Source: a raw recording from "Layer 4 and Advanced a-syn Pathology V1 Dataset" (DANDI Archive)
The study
Alpha-synuclein preformed fibrils, which seed Lewy-like aggregates, were injected into mouse primary visual cortex (V1), and neuronal calcium was imaged there in vivo months later. One part follows layer 4 (Scnn1a-Cre:GCaMP8s mice); the other, including this mouse, follows advanced pathology in Thy1-jRGECO1a mice.

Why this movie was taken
It is one of many runs, spontaneous or with visual stimulation, collected to follow V1 activity. This is live mouse 1229, 13 months after injection; the file does not say whether it received fibrils or was a control. The run is labelled DG, read as drifting gratings; stimulus times are not stored. Two-photon imaging of jRGECO1a, a red calcium indicator in excitatory neurons that brightens when they fire; it does not label aggregates. Left: fluorescence, fixed contrast. Right: rise above each pixel's 30th percentile in this clip (dF/F), black 0% to white +59%; fine speckle is noise, embossed edges are tissue motion. The clip is 59.6 s, 150 frames, cut from a longer run (raw frames 562-1161 of 1500, 10 per second). Four raw frames are averaged per frame (0.4 s), then smoothed in time and space and rigidly aligned (shifts up to 7 px), so brief events are blurred. Bleaching is not corrected. Scale not recorded; the view may be rotated or mirrored.

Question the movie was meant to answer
How does calcium in V1 excitatory neurons behave over time during a visual stimulation run at this late stage, and where in the field does it change?

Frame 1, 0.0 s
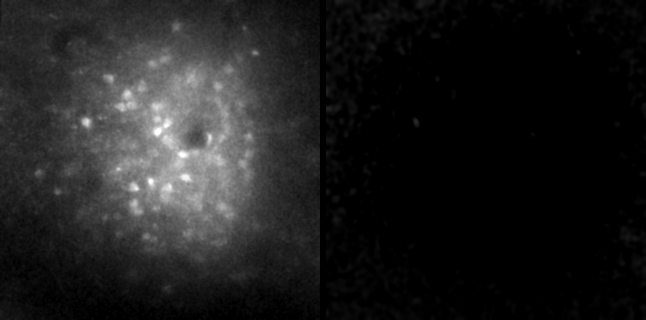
The population here is excitatory neurons of mouse V1, mostly pyramidal cells under the Thy1 promoter, in a living cortex 13 months after injection. Spikes open voltage-gated calcium channels, calcium binds jRGECO1a and fluorescence rises within tens of milliseconds, then falls as pumps and exchangers clear the ion; in V1 of anaesthetised Thy1-jRGECO1a mice it halves in about 0.1-0.2 s (PMC6181368). In healthy V1, gratings drive sparse subsets of orientation-tuned cells, while locomotion and arousal can lift the whole network together. Alpha-synuclein seeded by fibrils accumulates largely in excitatory neurons and their presynaptic terminals, so the run asks whether such firing persists late on; this mouse's treatment is unknown.

Several dozen somata stand out from a diffuse glow of dendrites and axons, the neuropil. A round unlabelled gap among them is probably a blood vessel in cross-section. Steady soma brightness mixes indicator expression with resting calcium, so the brightest cells are not necessarily the most active.

How active the network is cannot be told from this one frame. dF/F is essentially zero across the labelled patch, apart from a few faint spots and noise at the dim margins, but that says only that the tissue is no brighter than its reference level for the clip, not that the neurons are silent. Whether a grating is on is also unknown.

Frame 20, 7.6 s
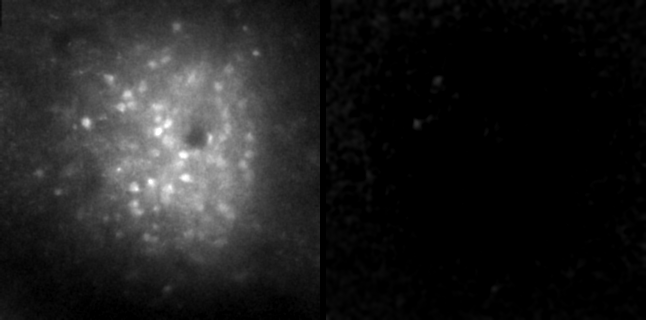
The labelled tissue brightens slowly and together, by about 4% over these 7.6 s, while no soma shows the quick rise and decay of a burst. Neuropil and most somata share the gain, and even the unlabelled vessel-like gap gains about 6%, so light from outside the focal plane contributes. The dF/F view stays black because this early brightness is still below its reference level; it does not show constant calcium. A slow rise in shared input to the neuropil is possible, but slow focal drift is at least as likely. Isolated spikes could also go unseen, because one or two add too little calcium to jRGECO1a to survive the averaging. With stimulus times missing, this cannot show whether these cells fail to respond to gratings.

Two faint dF/F spots persist or slowly strengthen. One lies on the flank of the isolated bright soma, as slight tissue displacement would produce; the other covers a soma nearer the upper edge of the patch, which has gained only about 5%. Neither has the shape of a spike-driven transient, though a small, sustained calcium rise cannot be excluded.

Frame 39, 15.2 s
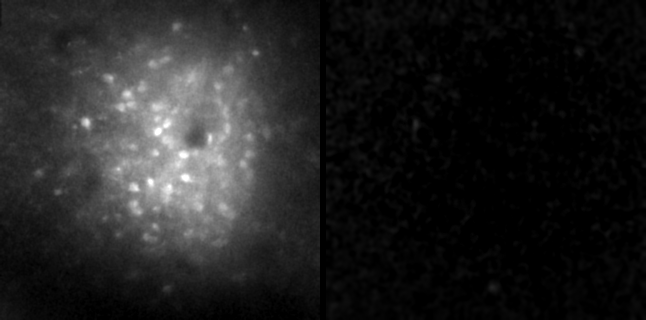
The labelled tissue keeps brightening at the same slow pace, now about 9% above its opening level, and still no soma brightens and decays as it would after a burst. The clearest change in a single cell is a small soma near the lower margin, which climbs from about 10% to nearly 40% above its starting brightness between 7.6 and 15.2 s, well ahead of its surroundings. Such a smooth climb without decay would need continuous firing if it were calcium; the cell coming slowly into focus explains it more easily. It is not yet visible in dF/F, which stays clipped at zero while brightness is low.

The flank spot at the isolated soma peaks at about 12 s and is reduced to a sliver by 14.0-15.2 s, which again suggests slight displacement. The spot on the upper soma stays, and a weak one beside a small bright cell at the opposite upper margin returns after fading. One dim soma below the lower margin holds a weak, round signal, about 10% above its start, which could be a small calcium rise or a focus change.

Low-level speckle now extends across the patch because the slow gain has brought much of the tissue near its reference level. A faint neuropil rise remains possible, but a small focal shift is equally plausible.

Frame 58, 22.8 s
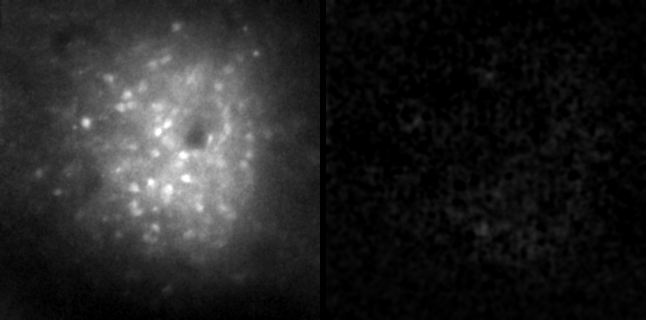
The labelled tissue continues its slow, diffuse gain, about 2% over this interval, with no burst-like transient. From about 19-20 s the gain shows as weak dF/F in the neuropil, but what begins then is its visibility: brightness has been climbing since the start and only now passes the reference level. The lower half of the patch has gained most, about 13-15% by 22.8 s against 7-11% in the upper half. Small dark holes appear to fall on some bright somata, so the surrounding neuropil gains while those cell bodies do not.

The small soma near the lower margin leads, now about two-thirds brighter than at the start and visible in dF/F from about 20 s, without decay. From about 22 s fine structure softens slightly across the patch, and the dim soma below the margin loses more than 10% of its brightness at the same time. That combination points to a small shift of the tissue.

Shared subthreshold or sparse input to many dendrites and axons could still produce part of the diffuse gain, perhaps with a change in arousal or stimulus. Slow focal drift accounts better for neighbouring cells changing in opposite directions.

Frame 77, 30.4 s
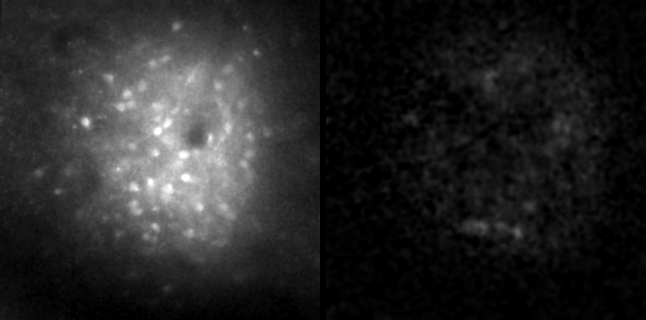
The labelled tissue keeps gaining slowly, about 3% over this interval, and a short row of somata near the lower margin pulls further ahead. The row's members do not start together: the small soma noted earlier leads, a neighbour shows beside it by 23.6 s, and the rest gain through 27-30 s, including one further along that looks brighter and sharper. By 30.4 s they stand about 30-75% above their starting brightness. Fainter patches persist in neuropil near the upper part and on the outer side of the vessel-like gap.

The diffuse dF/F jumps by 1-2% at about 24 s, mainly in the lower half, then eases by 25.6 s. Fine structure is slightly softened from about 22 to 25 s, and a signal beside the isolated soma comes and goes with it, so a brief tissue shift probably explains this jump, although a weak shared rise in activity riding on it cannot be excluded.

Repeated low-rate firing could sustain calcium in the row for several seconds, because new entry would offset clearance. But no cell shows a sharp onset and decay, and staggered, smooth gains with sharpening are what somata at slightly different depths would show as focus drifts. Neither ties the change to gratings.

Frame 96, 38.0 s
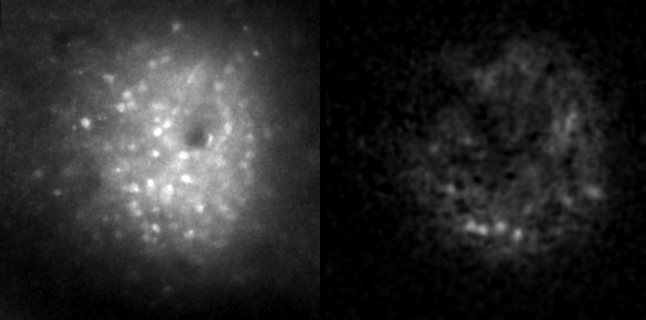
The slow, regional gain continues, about 3% more over the patch, still without a burst-like transient. The row near the lower margin resolves from a smear into about four soma-sized spots by 32.8 s and roughly doubles its dF/F, to 30-40%, by 38.0 s. A separate soma at the outer margin is the quickest change so far: it brightens by about a fifth between 30.4 and 32.0 s, then holds without decay. Streaky neuropil on the outer side of the vessel-like gap climbs gradually too.

If this is calcium, these neurons would have to keep firing for many seconds, since jRGECO1a signal normally decays within a second or so of the last spike. Slow axial drift is the better explanation. While these cells gain, the isolated soma slips back almost to its opening brightness and more than a third of the bright somata lose contrast against their surroundings. Few of them actually dim; most appear as dark holes in dF/F because the neuropil around them brightens. Shading around the gap broadens slightly. That is what slightly different tissue entering focus would produce. Sustained firing within the row or the outer soma remains possible, but nothing here shows stimulus-locked activity.

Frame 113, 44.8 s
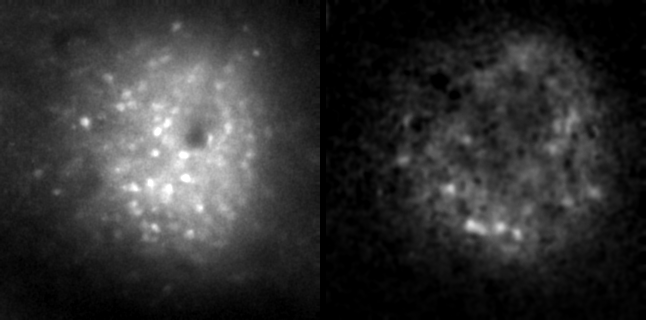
The labelled tissue brightens steadily, by about 2% from 38 to 43.6 s, then abruptly faster: from 44.0 s nearly the whole patch gains close to 3% in 0.8 s. This is the fastest shared change so far, and the somata are still sharp while it happens. A brief rise in synaptic or spiking activity across the network, as arousal or a stimulus can give, would look like this, but so could a small focal jump, and neither a stimulus nor arousal can be assigned as its cause.

The row near the lower margin stays elevated and strengthens without separate rises and decays. Above the row, another spot strengthens gradually, but it lies on one flank of an elongated soma with a dark hole beside it. Two somata near the upper margin, on the isolated soma's side, dim by a few percent and become dark holes by 44.8 s, while a sliver returns beside the isolated soma. These neighbouring gains and losses favour slow focal drift with some displacement for the gradual changes, although a real calcium component in the neuropil or row remains possible.

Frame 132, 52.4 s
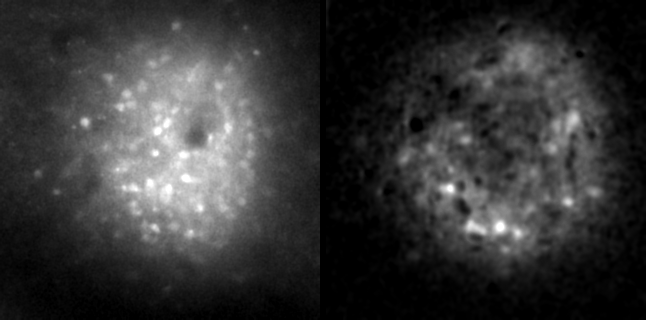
The cortex moves, and a shared rise in fluorescence comes just before the movement shows. The fast gain across the patch peaks at about 45.2-45.6 s, some 4-5% above its level 1.5 s earlier, and about a third of it is lost by 48 s. It is present in neuropil from centre to rim, larger there than in most somata, and absent from the unlabelled vessel-like gap. A brief arousal-linked calcium rise in dendrites and axons would fit. A quick change of depth remains an alternative, because at 46.0-47.2 s nearly all somata smear in the same oblique direction and many turn into dark dF/F holes, before sharpening again by 48.8 s. Those holes are light spread out by motion, not calcium leaving the neurons.

The mouse probably shifted posture or ran; in healthy V1, nearly half of superficial excitatory neurons respond to running during visual stimulation (PMC5030095). No large surge of single cells follows here, although the blur would hide modest ones.

Afterward the slow gain resumes, about 3% by 52.4 s. A soma-sized spot near the lower outer margin becomes clear from 48.8 s and persists, the outer neuropil streak and the elongated soma's flank strengthen, the row stays high, and a dark hole stays at the isolated soma. These fit continuing drift in tissue depth better than new firing, though sustained activity cannot be ruled out.

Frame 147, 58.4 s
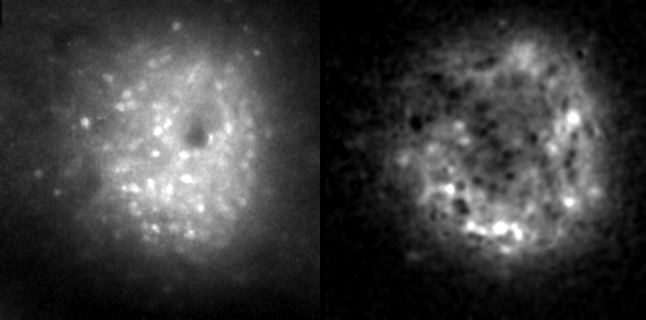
The tissue keeps gaining signal, about 4-5% more over this interval, with no burst-like transient. The row near the lower margin stays high, with its brightest soma at the ceiling of the dF/F display. The upper end of the outer neuropil streak condenses into a soma-sized spot, most clearly from 56.4 s, and the lower outer soma brightens alongside it. Cells that had been inconspicuous join gradually: one soma on the isolated soma's side of the vessel-like gap and another spot just below the row each gain more than 10 percentage points of dF/F by 58.4 s.

Neuropil rises more around the patch's rim than in its centre, by 58.4 s about 26% against 15%, while small dark holes persist on many somata. Cells at the rim and centre could meet a shifting focal plane differently if the cortex is curved or tilted, probably giving this ring. The isolated soma stays within a few percent of its opening brightness, so its hole mostly marks the gain of the tissue around it. Slow calcium accumulation in a few rim neurons remains possible, but would require sustained firing.

Nothing here resembles a stimulus-like response, and it cannot separate pathology from a quiet network or untuned cells.

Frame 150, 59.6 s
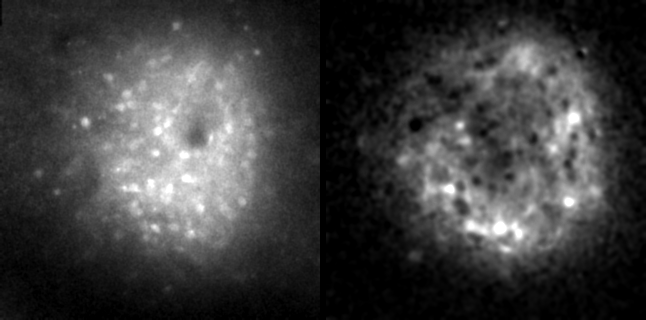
The network ends the clip with no burst-like transient, though the diffuse gain quickens slightly: the patch brightens by about 1% in this last 1.2 s, most of it by 58.8 s. The vessel-like gap brightens with it, which suggests a change in tissue position or out-of-focus light more than calcium. The row near the lower margin and the two outer somata keep or slightly extend their raised signal. In this line jRGECO1a halves within about 0.2 s once grating-driven firing stops (PMC6181368), so signals held this long imply either continuous firing or, more probably, a shifted focal plane.

A soma-sized spot on the isolated soma's side of the vessel-like gap becomes brighter and more compact by 59.2 s, from about 39% to 48% dF/F at the end. It continues a climb of several seconds. It could be a modest calcium rise, but the clip ends before any decay could confirm it. The isolated soma's own brightness barely changes; its hole stands out because the tissue around it has gained.

Overall, this minute shows a slow, patch-wide gain, probably dominated by tissue position, with no identifiable grating response. It cannot show whether late alpha-synuclein pathology altered these neurons' firing.

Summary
Pyramidal neurons in V1 fire when excitatory input outweighs local inhibition. Each spike lets calcium into the soma and neurites, and pumps then clear it, so jRGECO1a should brighten quickly and decay within about a second. Healthy V1 adds shared, arousal-linked gain to stimulus-selective firing.

Here the labelled patch brightened almost steadily from the first frame, by about 9% at 15.2 s and 36% at the end. The dF/F view hides the first 19-20 s of this because early brightness lies below its reference level. A short row of somata near the lower margin gained one after another, the first from about 9 s, and formed about four spots by 32.8 s that stayed elevated to the end. At 44.0-45.6 s nearly the whole patch rose a further 4-5%, just before movement smeared the somata at 46.0-47.2 s; about a third of that was lost by 48 s. Rim neuropil and a few more somata then kept gaining, while many bright somata, changing little themselves, became dark holes in dF/F. The patch's fine structure changed progressively and some cells came into view, which fits changing tissue depth better than firing, though some sustained calcium rise remains possible.

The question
The movie answers this partly for where and when the signal changes, but not for visual responses or pathology. Fluorescence is lowest at 0.0 s and climbs throughout, most in the lower half and rim; by 38.0 s the lower row and outer neuropil lead, and at 52.4 and 59.6 s the gain forms a ring with a weaker centre around the vessel-like gap. No neuron shows a clear burst-like rise and decay, and no grating-locked pattern appears. Single-cell transients below about 20% would mostly be lost in averaging and noise. Larger ones were common in another field of this mouse during a spontaneous run a month earlier, yet were absent from a second gratings-labelled run at 13 months; depth, field and arousal may all differ. Stimulus times are missing. Without treatment identity or a control, the quiet cannot be attributed to alpha-synuclein.

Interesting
1. The lower row climbs in a staggered way and stays raised for more than 30 s. Its neurons could receive persistent input or clear calcium poorly, which would matter in diseased cells. Confidence is low, because a focal shift explains it more easily. Simultaneous multi-plane imaging with a calcium-insensitive structural marker would separate these, and cell-attached recording would show spiking.

2. A patch-wide rise of 4-5% precedes the visible movement by about a second, without appearing in the vessel-like gap. It may be arousal-linked input to dendrites and axons, or a quick change in depth as the animal began to move. Confidence is high that fluorescence rose, and low for the cause. Treadmill and pupil records across many movements, with a structural marker, in fibril-injected and control mice, would test it.

3. Shading around the vessel-like gap broadens slightly by 38.0 s, and neuropil there gains less than at the rim. The vessel might dilate, with blood absorbing more light, although drift or a curved focal plane is likelier. Confidence is low. Fluorescent dextran in the plasma, imaged alongside a structural marker, would track vessel diameter and depth.

